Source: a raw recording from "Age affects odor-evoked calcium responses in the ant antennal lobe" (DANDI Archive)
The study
The authors image calcium in the antennal lobe of living clonal raider ants (Ooceraea biroi) given five general odorants, two alarm pheromones or paraffin oil solvent, and ask whether odour coding differs between two-week-old, nurse-like and two-month-old, forager-like workers.

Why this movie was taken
It is one of many trials across ages, odours and two concentrations (3% and 48%). Here a 15-day-old worker gets 3% propionic acid, triggered from 2.4 to 7.4 s (raw metadata says 3 s). Line B ants carry ie1-DsRed, ObirOrco-QF2 and 15xQUAS-GCaMP6s; GCaMP6s reports calcium in Orco-positive sensory axons in the glomeruli. Right lobe, up lateral, right anterior (the picture may be rotated or mirrored). Top row: mean of 4 planes 25-70 µm deep; bottom: 85-130 µm. Left: fluorescence, contrast set per row; right: dF/F against the first 3 volumes, dark grey no change, brighter a rise, black a fall. 40 two-photon volumes, 1.21 s apart, 0-47.18 s; 0.385 µm per pixel. Only 8 of 33 planes are used, so other glomeruli are missed. Planes are aligned in x and y only: depth motion can cause flicker or mottling, and bleaching slow dimming.

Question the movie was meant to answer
Does fluorescence in the glomeruli change around the odour pulse, and if so where, when and in which direction?

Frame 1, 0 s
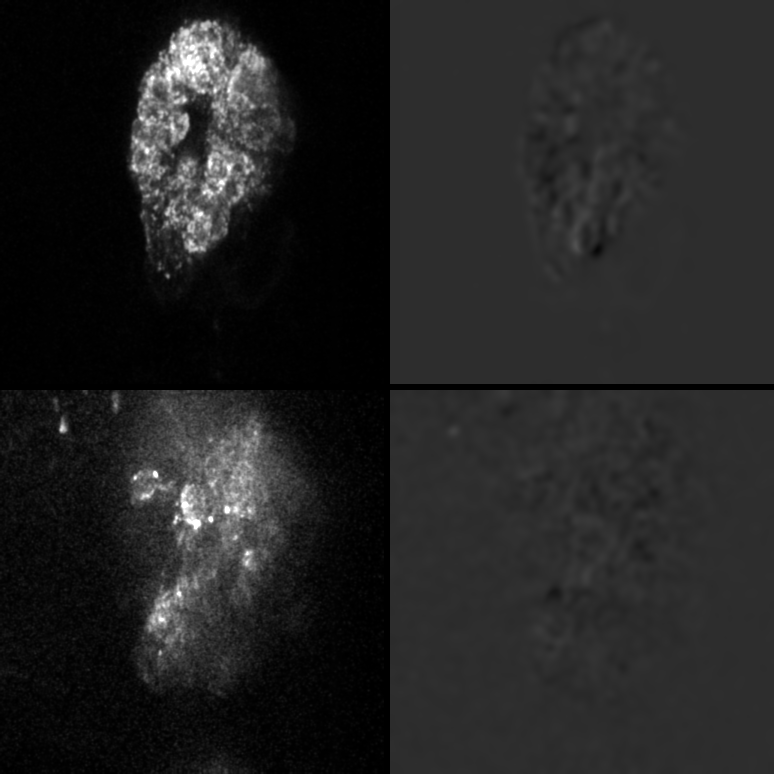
The antennal lobe is the ant's first olfactory relay, where sensory axons from the antenna end in glomeruli, each thought, from work in other insects, to collect neurons sharing a receptor. An odorant opens the receptor-Orco cation channel in the antenna, spikes travel to the terminals, and calcium enters through voltage-gated channels, making GCaMP6s brighter. Projection neurons and local interneurons also meet here, but they should be unlabelled, so the movie reports sensory input. The trial probes whether weak propionic acid drives any of these inputs. In other insects many acids are sensed by ionotropic receptors without Orco, so a sparse or absent response is plausible.

The lobe is now at rest, before odour. Resting GCaMP6s fluorescence outlines tightly packed glomeruli in the shallow planes, around a dark core that probably carries unlabelled neurites. Deeper, fewer glomeruli stand out through scattered light, with bright puncta that may be dense axon swellings or autofluorescent granules. The dF/F maps are nearly flat, partly because this volume belongs to its own baseline. The paired light and dark edges around one shallow glomerulus suggest slight tissue movement rather than calcium change, setting the noise a real response must exceed.

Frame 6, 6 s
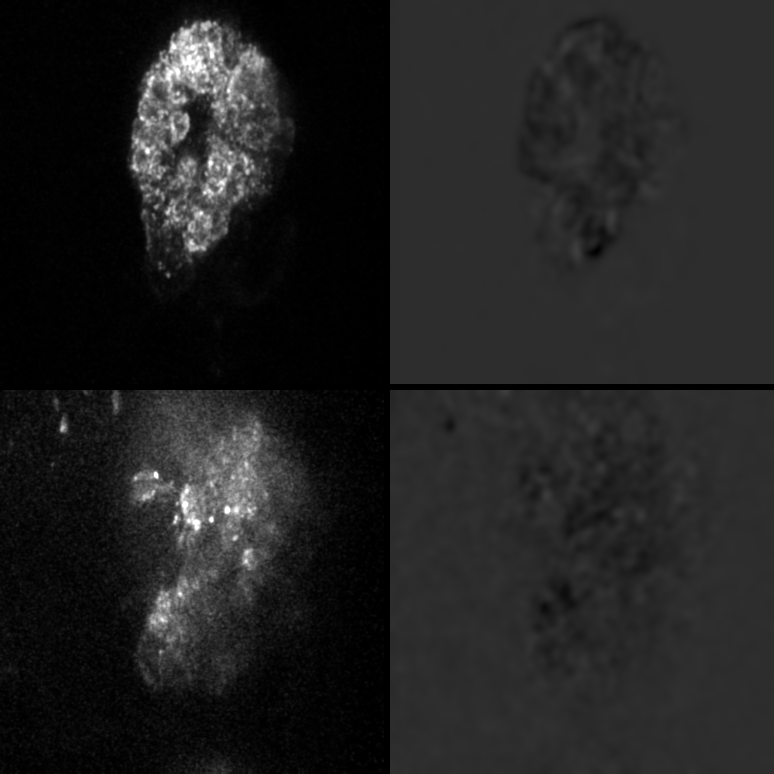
Three volumes into the odour pulse, the Orco-positive terminals show no clear calcium rise: no glomerulus at either depth brightens as a whole and stays bright. GCaMP6s usually responds within a second of strong firing, so a robust input should have begun to show, unless the odour reached the antenna late.

Instead, from about 5 s the lobe dims slightly and patchily, by about 4% in the shallow planes and 6% in the deeper ones. Odour could lower terminal calcium by inhibiting tonically active receptor neurons, as some odours do in flies by closing constitutively open receptors (PMC5676773), or through presynaptic GABA from local interneurons. It is too early to choose: the same ant given solvent alone dims about as much in its shallow planes by now, though not in its deep ones, and here a bright spot outside the main glomerular mass dims too, which small depth motion or bleaching could explain. The shallow glomerulus with paired light and dark edges already flickered before the pulse, so its darkening is not evidence of suppression.

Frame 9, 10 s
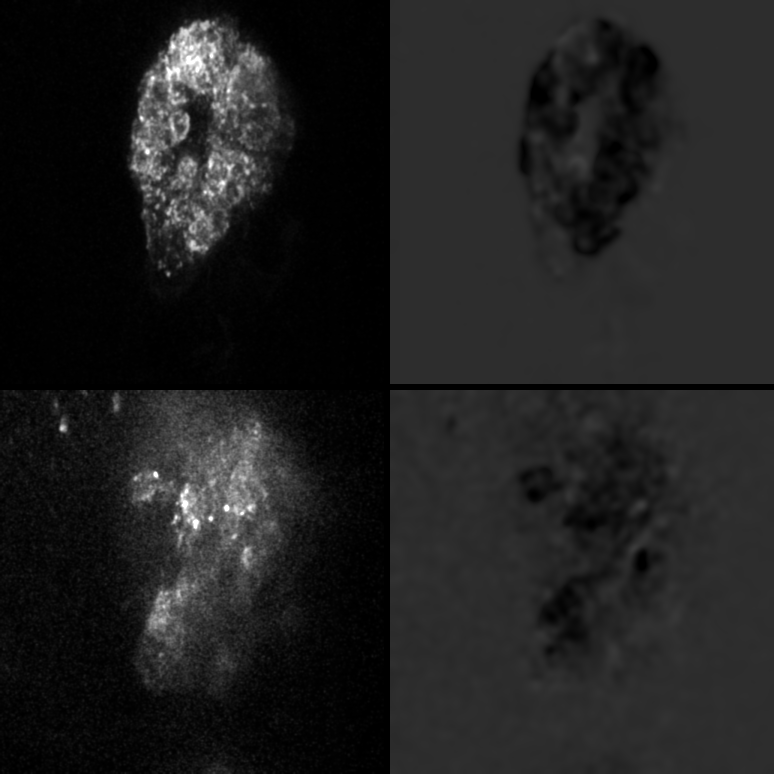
The Orco-positive terminals still show no calcium rise after the odour ends at about 7.4 s, but a coherent fall in their fluorescence has set in, which is the main candidate for a response. From 6 s the dimming spreads through most of the lobe and deepens volume by volume without easing, reaching about 14% in a typical shallow region and 11% in a deep one by 10 s. The same ant given solvent alone has lost only about 4% in its shallow planes by this time and nothing in its deep ones, so bleaching at that rate cannot account for it.

Movement in depth is also a weak explanation for the bulk of the loss: glomerular outlines and fine texture stay almost unchanged while they fade. Only the glomerulus at the core edge holds its signal.

Some dark patches now match glomeruli, including the isolated deep one. Reduced tonic firing or broad presynaptic inhibition is therefore plausible. In flies, acetic acid produces a strong inhibitory chloride signal in antennal Orco neurons without a calcium response (PMC6957311), a possible parallel. Unlabelled ionotropic-receptor inputs could also recruit local interneurons, speculatively.

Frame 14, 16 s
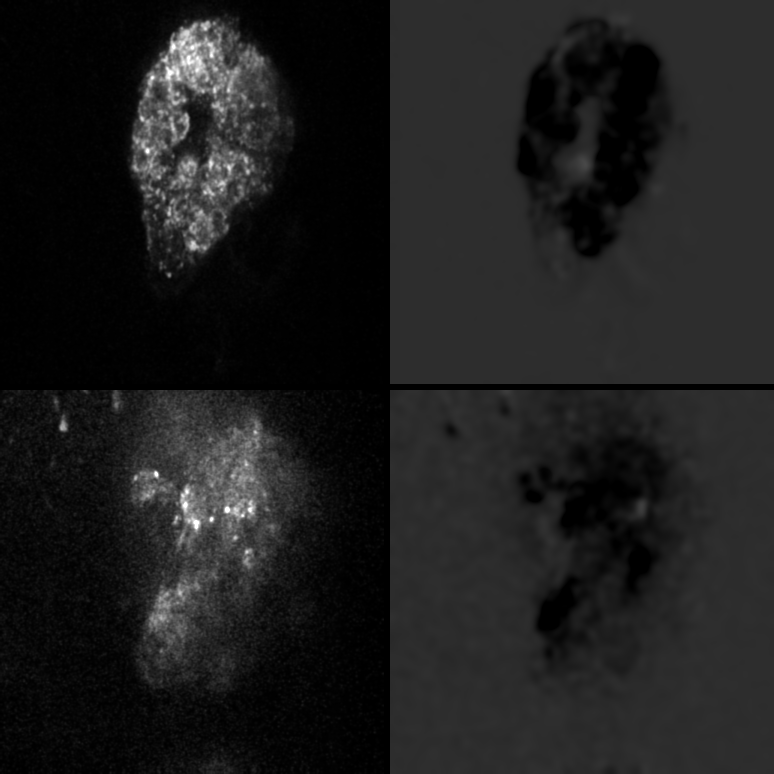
The fluorescence of the Orco-positive terminals keeps falling about 8 s after the odour ended, then begins to level off. Nearly every shallow region and every deep region sampled has dimmed, typically by about 20%, along one smooth course: roughly 2% per second between 5 and 15 s, flattening by 16 s. No glomerulus shows a calcium rise.

The solvent trial in this ant falls only about 0.5% per second in the shallow planes, reaching 8%, whereas a second 3% propionic acid trial in the same ant and two trials in other recordings repeat the steep early fall. That pattern favours an effect of the odour over bleaching or chance drift, especially as glomerular outlines remain close to those at rest.

Its cause is open. Lasting suppression of tonic firing, slow clearance of the acid or slow GABA action could lower terminal calcium; acidification could also dim GCaMP6s without any calcium change. A fall outlasting the pulse by this much is slow for brief presynaptic inhibition. Some depth drift contributes: one small deep spot brightens within a dimming region, and a spot outside the glomerular mass fades somewhat.

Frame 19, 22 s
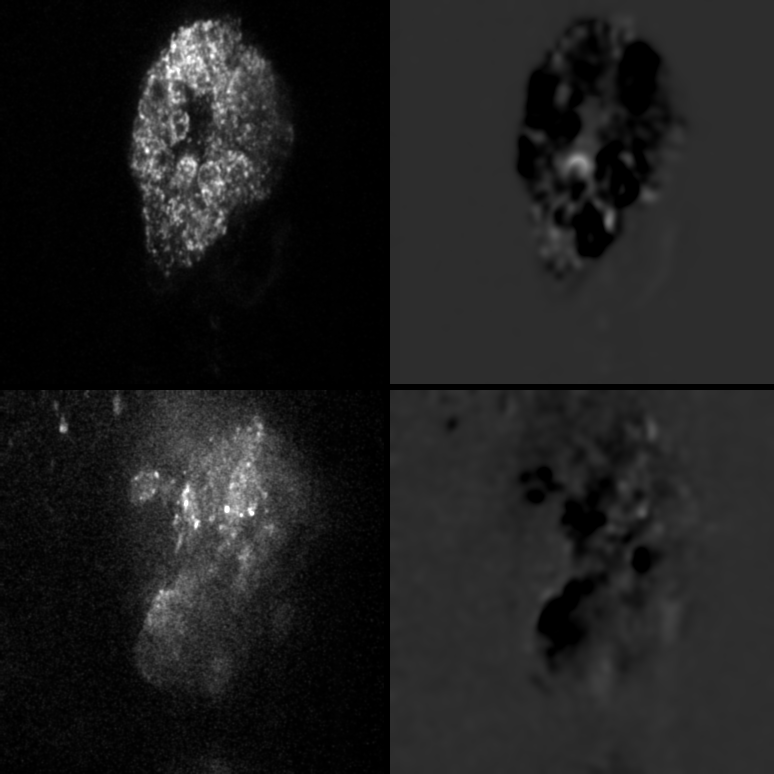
The Orco-positive terminals still show no odour-like calcium rise about 15 s after the pulse; the new event is more likely the lobe shifting. From 16 to 21 s the broad dimming levels out, with only small fluctuations and no recovery, so whatever lowered terminal fluorescence is lasting far longer than the odour. Bleaching alone would have carried on downward.

By 22 s, both depths change sharply within about one volume. A shallow glomerulus beside the neurite core gains a bright crescent while its neighbours stay dark, and small gains and losses alternate within other glomeruli. Deep in the lobe, a strip of terminals emerges as the large glomerular mass at the opposite end darkens and its outline changes.

A shared receptor input should brighten a glomerulus more uniformly, whereas a crescent and altered outlines fit a new optical section through it. Contraction of head muscles or the gut passing through the brain could move the tissue, though neither is visible. A late local calcium rise in the crescent cannot be excluded, but dF/F now partly compares different terminals with the baseline.

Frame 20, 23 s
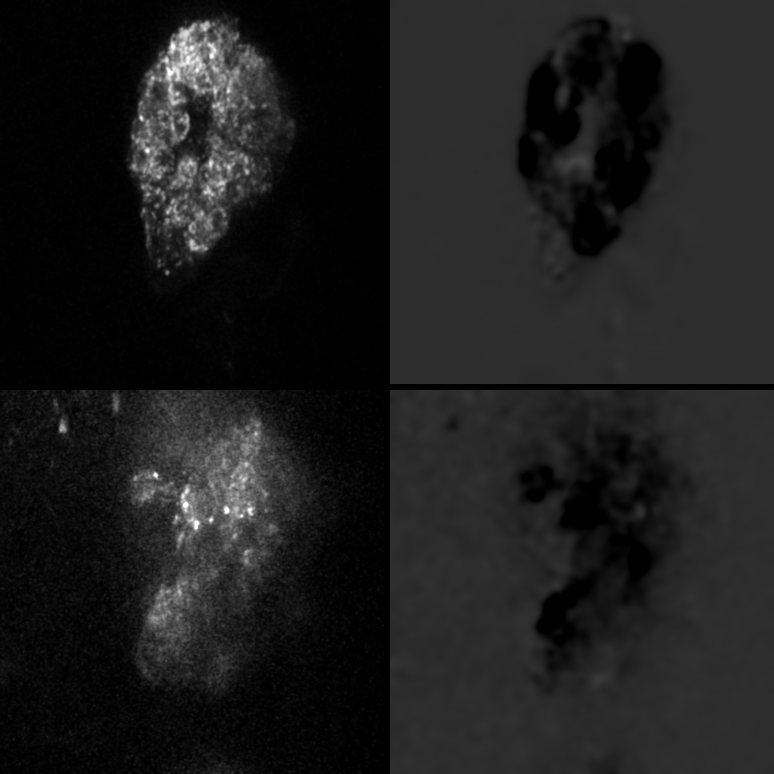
The antennal lobe probably moved back toward its earlier depth, so the sudden change at 22 s was a brief displacement rather than a late sensory response. Within one volume the bright crescent beside the neurite core shrinks to the faint core-edge brightening seen before. At the same time, a rounded glomerulus near the narrow end of the shallow lobe regains its outline, the deep strip of terminals disappears, and the large deep glomerular mass partly recovers. GCaMP6s could lose some signal in a second, but calcium decay alone would not make gains and losses reverse together at both depths or restore glomerular outlines. A brief muscle or gut movement is a plausible cause, though neither is visible.

With the outlines back, the fluorescence of the Orco-positive terminals is still about 20-25% below baseline some 16 s after odour, much as before the jump. The displacement therefore sits on top of the broad fall and does not explain it; lower resting calcium remains a leading possibility, with acidification, some bleaching and residual drift as alternatives. There is still no odour-like rise.

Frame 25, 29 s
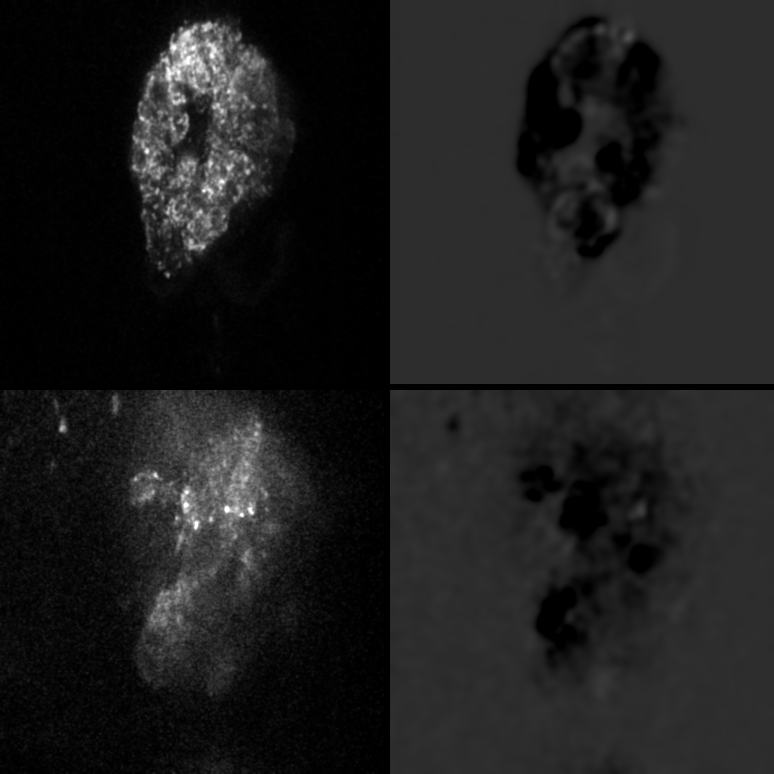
The broad fall in the fluorescence of the Orco-positive terminals persists about 22 s after the pulse, with only a slight easing and still no odour-like calcium rise. Shallow dimming holds at 24-25 s. At 27 s a bright ring then appears around a glomerulus near the narrow end and persists to 29 s, with a partly dark centre. A weaker rim forms at the broad end by 29 s, as some neighbouring dark areas lighten.

In honeybees, sensory axons fill mainly the glomerular rim (PMC3807565), so a ring could in principle report terminal calcium. Its late onset, the dark centre and a faint curved outline sharpening outside the lobe instead favour a small shift in optical section.

In the deep planes, the band joining the dark patches lightens, but the main glomerular patches stay dark. Mean fluorescence regains only about 3% of baseline in the shallow planes, so any relaxation is slow. That is unlike brief presynaptic inhibition and closer to lasting suppression or another slow change in the terminals, with bleaching and displacement contributing.

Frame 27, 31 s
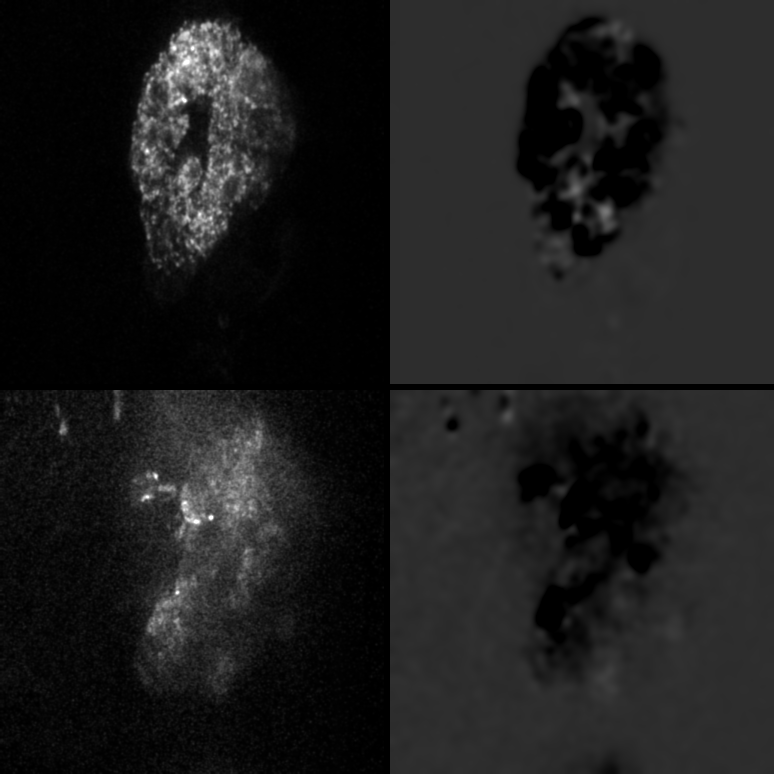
The antennal lobe has probably shifted in depth again, in one abrupt move. The Orco-positive terminals change little up to 30 s, apart from the narrow-end ring fading and some deep areas darkening. By 31 s, dark patches cover most shallow glomeruli, with small bright areas between them.

Anatomy changes along with brightness. The unlabelled core looks longer and more sharply cut, and the rounded glomeruli at the narrow end lose their outlines. In the deep planes, a row of bright puncta vanishes, while a short labelled strand appears between the isolated glomerulus and the main mass. Paired light and dark marks also form at a fibre-like structure outside the lobe.

Falling calcium could dim terminals but would not reshape the core or expose a strand. Like the shift at 22 s, this suggests intermittent body movement, perhaps muscle or gut, rather than odour signalling 24 s after the pulse. A calcium change hidden beneath it cannot be excluded.

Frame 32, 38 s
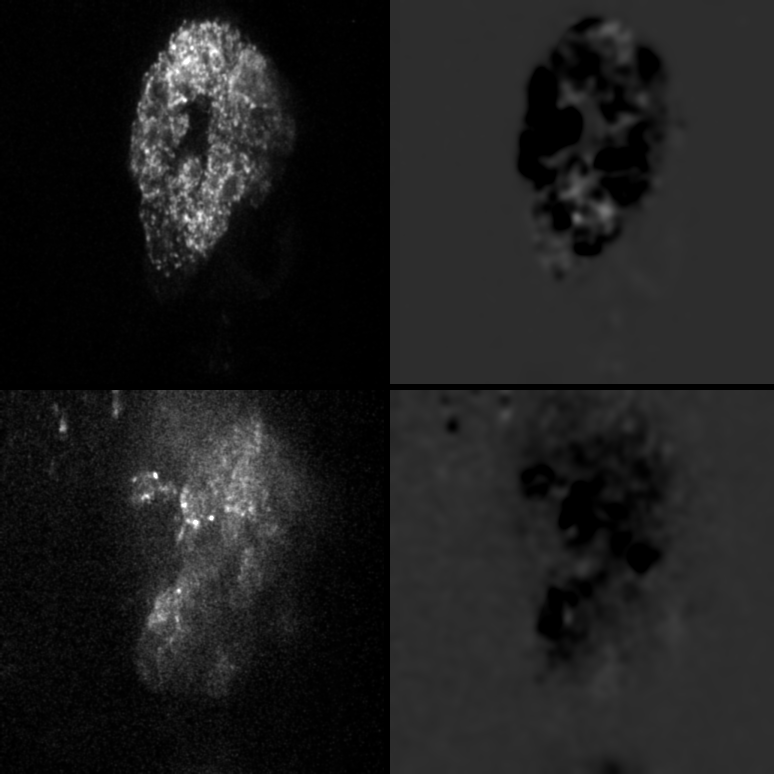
The antennal lobe probably moved further until about 33 s, stayed displaced for a few seconds, then moved partway back within one volume, with still no odour-like calcium rise in the Orco-positive terminals 30 s after the pulse. From 31 to 33 s the shallow bright areas, mainly at the narrow end, expand and strengthen strongly while neighbouring glomeruli darken, as expected when labelled terminals enter and leave the plane together. From 33 to 36 s little changes.

By 38 s many dark areas lighten at both depths, most broadly in the deep lobe. Anatomy reverses too: the neurite core looks shorter and less sharply cut, deep puncta reappear in the main mass, and the strand to the isolated glomerulus fades. Rising terminal calcium could brighten glomeruli but should not undo these outlines. The return is incomplete, and dark glomeruli beside the core even merge into a larger patch.

The reversal brings fluorescence back to roughly its level before the 31 s shift, about 20% below baseline. The extra darkness was therefore displacement, while the earlier loss remains underneath it.

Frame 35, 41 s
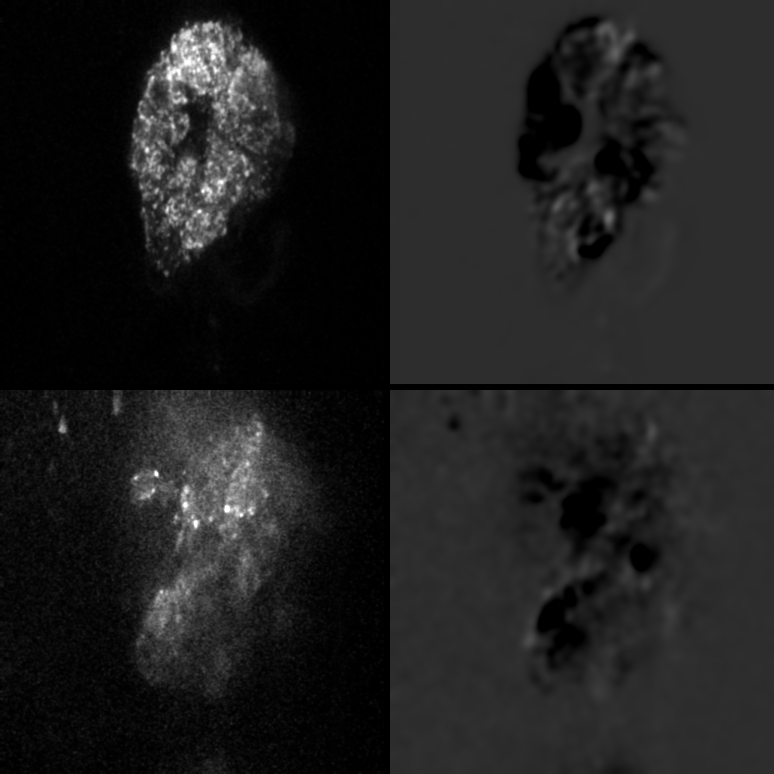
The antennal lobe probably crept back toward its earlier depth until 40 s, then shifted again within one volume. The Orco-positive terminals still show no odour-like calcium rise about 34 s after the pulse. From 38 to 40 s, shallow dark areas across the core from the persistent dark block ease gradually, while bright areas at the narrow end fade.

At 41 s, anatomy sharpens with the signal. Narrow-end glomeruli regain rounded outlines with bright and dark edges, and the faint curved outline outside the lobe strengthens, as near 29 s. Deep in the lobe, the isolated glomerulus regains its ring and puncta brighten in the main mass, while the opposite mass loses puncta and darkens further. Such mixed changes fit a new optical section better than receptor input.

Fluorescence overall is now about 16% below baseline, no lower than in this ant's solvent trial at the same time, so the odour-associated excess loss has gone or can no longer be told from bleaching and drift. The glomeruli on one side of the core stay dark throughout. Uniform bleaching would not single them out, so local displacement or lower resting calcium may contribute.

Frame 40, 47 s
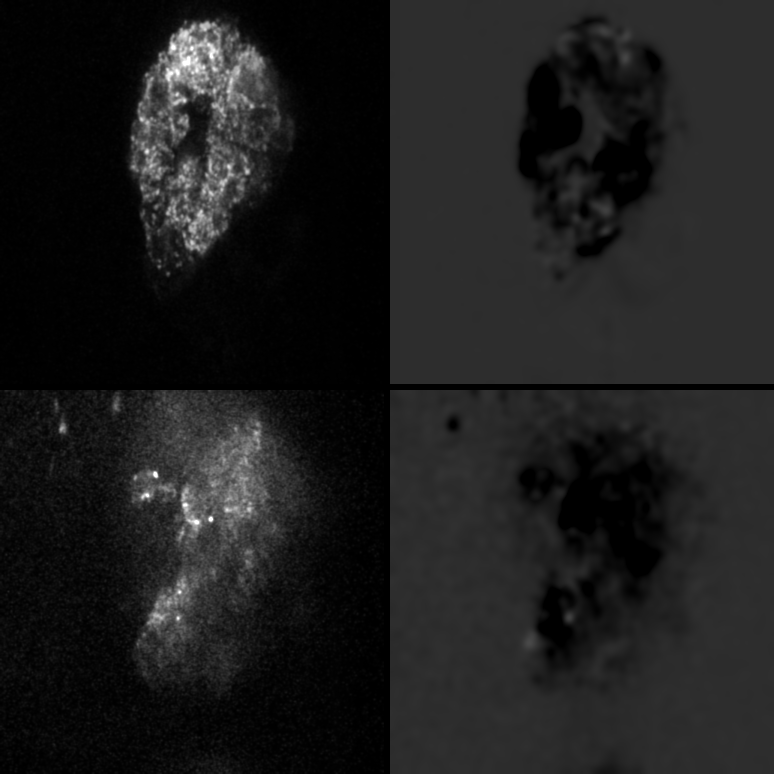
The antennal lobe probably kept shifting in depth to the end, and its Orco-positive terminals never showed a clear odour-like calcium rise. By 42 s the narrow-end glomeruli lose much of their bright and dark edging, and deep dark patches spread. Deep darkness eases slightly around 44-46 s, then covers most of the main mass at 47 s, while the row of puncta there dims, the isolated glomerulus loses part of its ring and the strand beside it shows again, as at 31 s. These late changes favour movement over synaptic inhibition. One small spot in the opposite deep mass brightens, too local for a glomerular response.

The persistent shallow dark glomeruli never recover, but the lobe as a whole now sits about 20% below baseline in the shallow planes, as in the solvent trial, so late darkness cannot be credited to odour. The early fall can: between 5 and 16 s it was about four times as steep as with solvent in the shallow planes, and other 3% propionic acid trials show it too. This trial therefore gives no evidence of excitation but suggests a slow, broad loss of signal associated with the odour. Whether that is inhibition of the sampled inputs or another effect on GCaMP6s remains unresolved; unsampled glomeruli and Orco-independent acid sensing also remain possible.

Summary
Orco-positive sensory axons carry odour-driven spikes from the antenna into glomeruli, where calcium entry should brighten GCaMP6s. At 0 s the terminals were at rest, outlining packed shallow glomeruli around a probably unlabelled neurite core, with fewer glomeruli visible deeper. During the pulse (2.4-7.4 s) no glomerulus brightened as a whole and stayed bright. Instead, from about 5 s nearly all regions dimmed together and smoothly, reaching about 20% below baseline at both depths by 16 s and then levelling off, with glomerular outlines largely preserved.

The lobe then probably shifted in depth several times on top of this. Signal and anatomy changed together at 22 s and largely reversed by 23 s. A ring appeared around a narrow-end glomerulus at 27-29 s, and larger shifts came at 31-33, 38 and 41 s, reshaping the core or exposing and hiding puncta and a strand. Glomeruli on one side of the core stayed dark to 47 s.

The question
Fluorescence changes around the pulse, and the direction is down. No sampled glomerulus shows a clear calcium rise during the odour or afterwards; later bright patches are fragmentary and accompany changes in outline. The fall begins near 5 s, covers almost all shallow and deep regions, runs at about 2% per second until about 15 s and then stops. The same ant's solvent trial fell only about 0.5% per second in the shallow planes, whereas a second propionic acid trial in this ant and two in other recordings repeat the steep fall. An odour-associated loss of signal is therefore likelier than bleaching or drift alone, although only one solvent trial was compared. By 41-47 s the shallow level is no lower than with solvent, so late darkness says nothing about odour. Lower resting calcium through inhibition is possible but not proved. Weak excitation could be hidden, and unsampled glomeruli or Orco-independent acid sensing remain untested.

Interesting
1. The fall is broad and slow and outlasts the pulse by about 8 s before levelling off. Propionic acid could suppress tonic firing, as inhibitory odours do in flies (PMC5676773), or act as acetic acid does on fly antennal Orco neurons, raising chloride without a calcium response (PMC6957311). Acidification dimming GCaMP6s itself is another possibility (fairly confident of the fall, low confidence in mechanism). More solvent trials, a calcium-insensitive pH-sensitive label in the same axons, antennal recordings and GABA receptor block would separate these. The same experiments would show why glomeruli on one side of the core stay darkest, where local tilt may add.

2. The lobe seems to shift in abrupt steps lasting about one to several seconds. Muscle, gut or haemolymph pumping could drive them (fairly confident of movement, unsure of cause). The solvent trial also shows large late changes in structure, so movement does not require odour. Filming the mouthparts, antennae and abdomen during imaging would test the cause.

3. The isolated deep glomerulus carries bright puncta around its rim. They could be large axon swellings, suggesting concentrated sensory input there, or autofluorescent granules (low confidence). Imaging ants without GCaMP6s, staining presynaptic proteins and testing whether puncta respond to a strong effective odour would distinguish them.

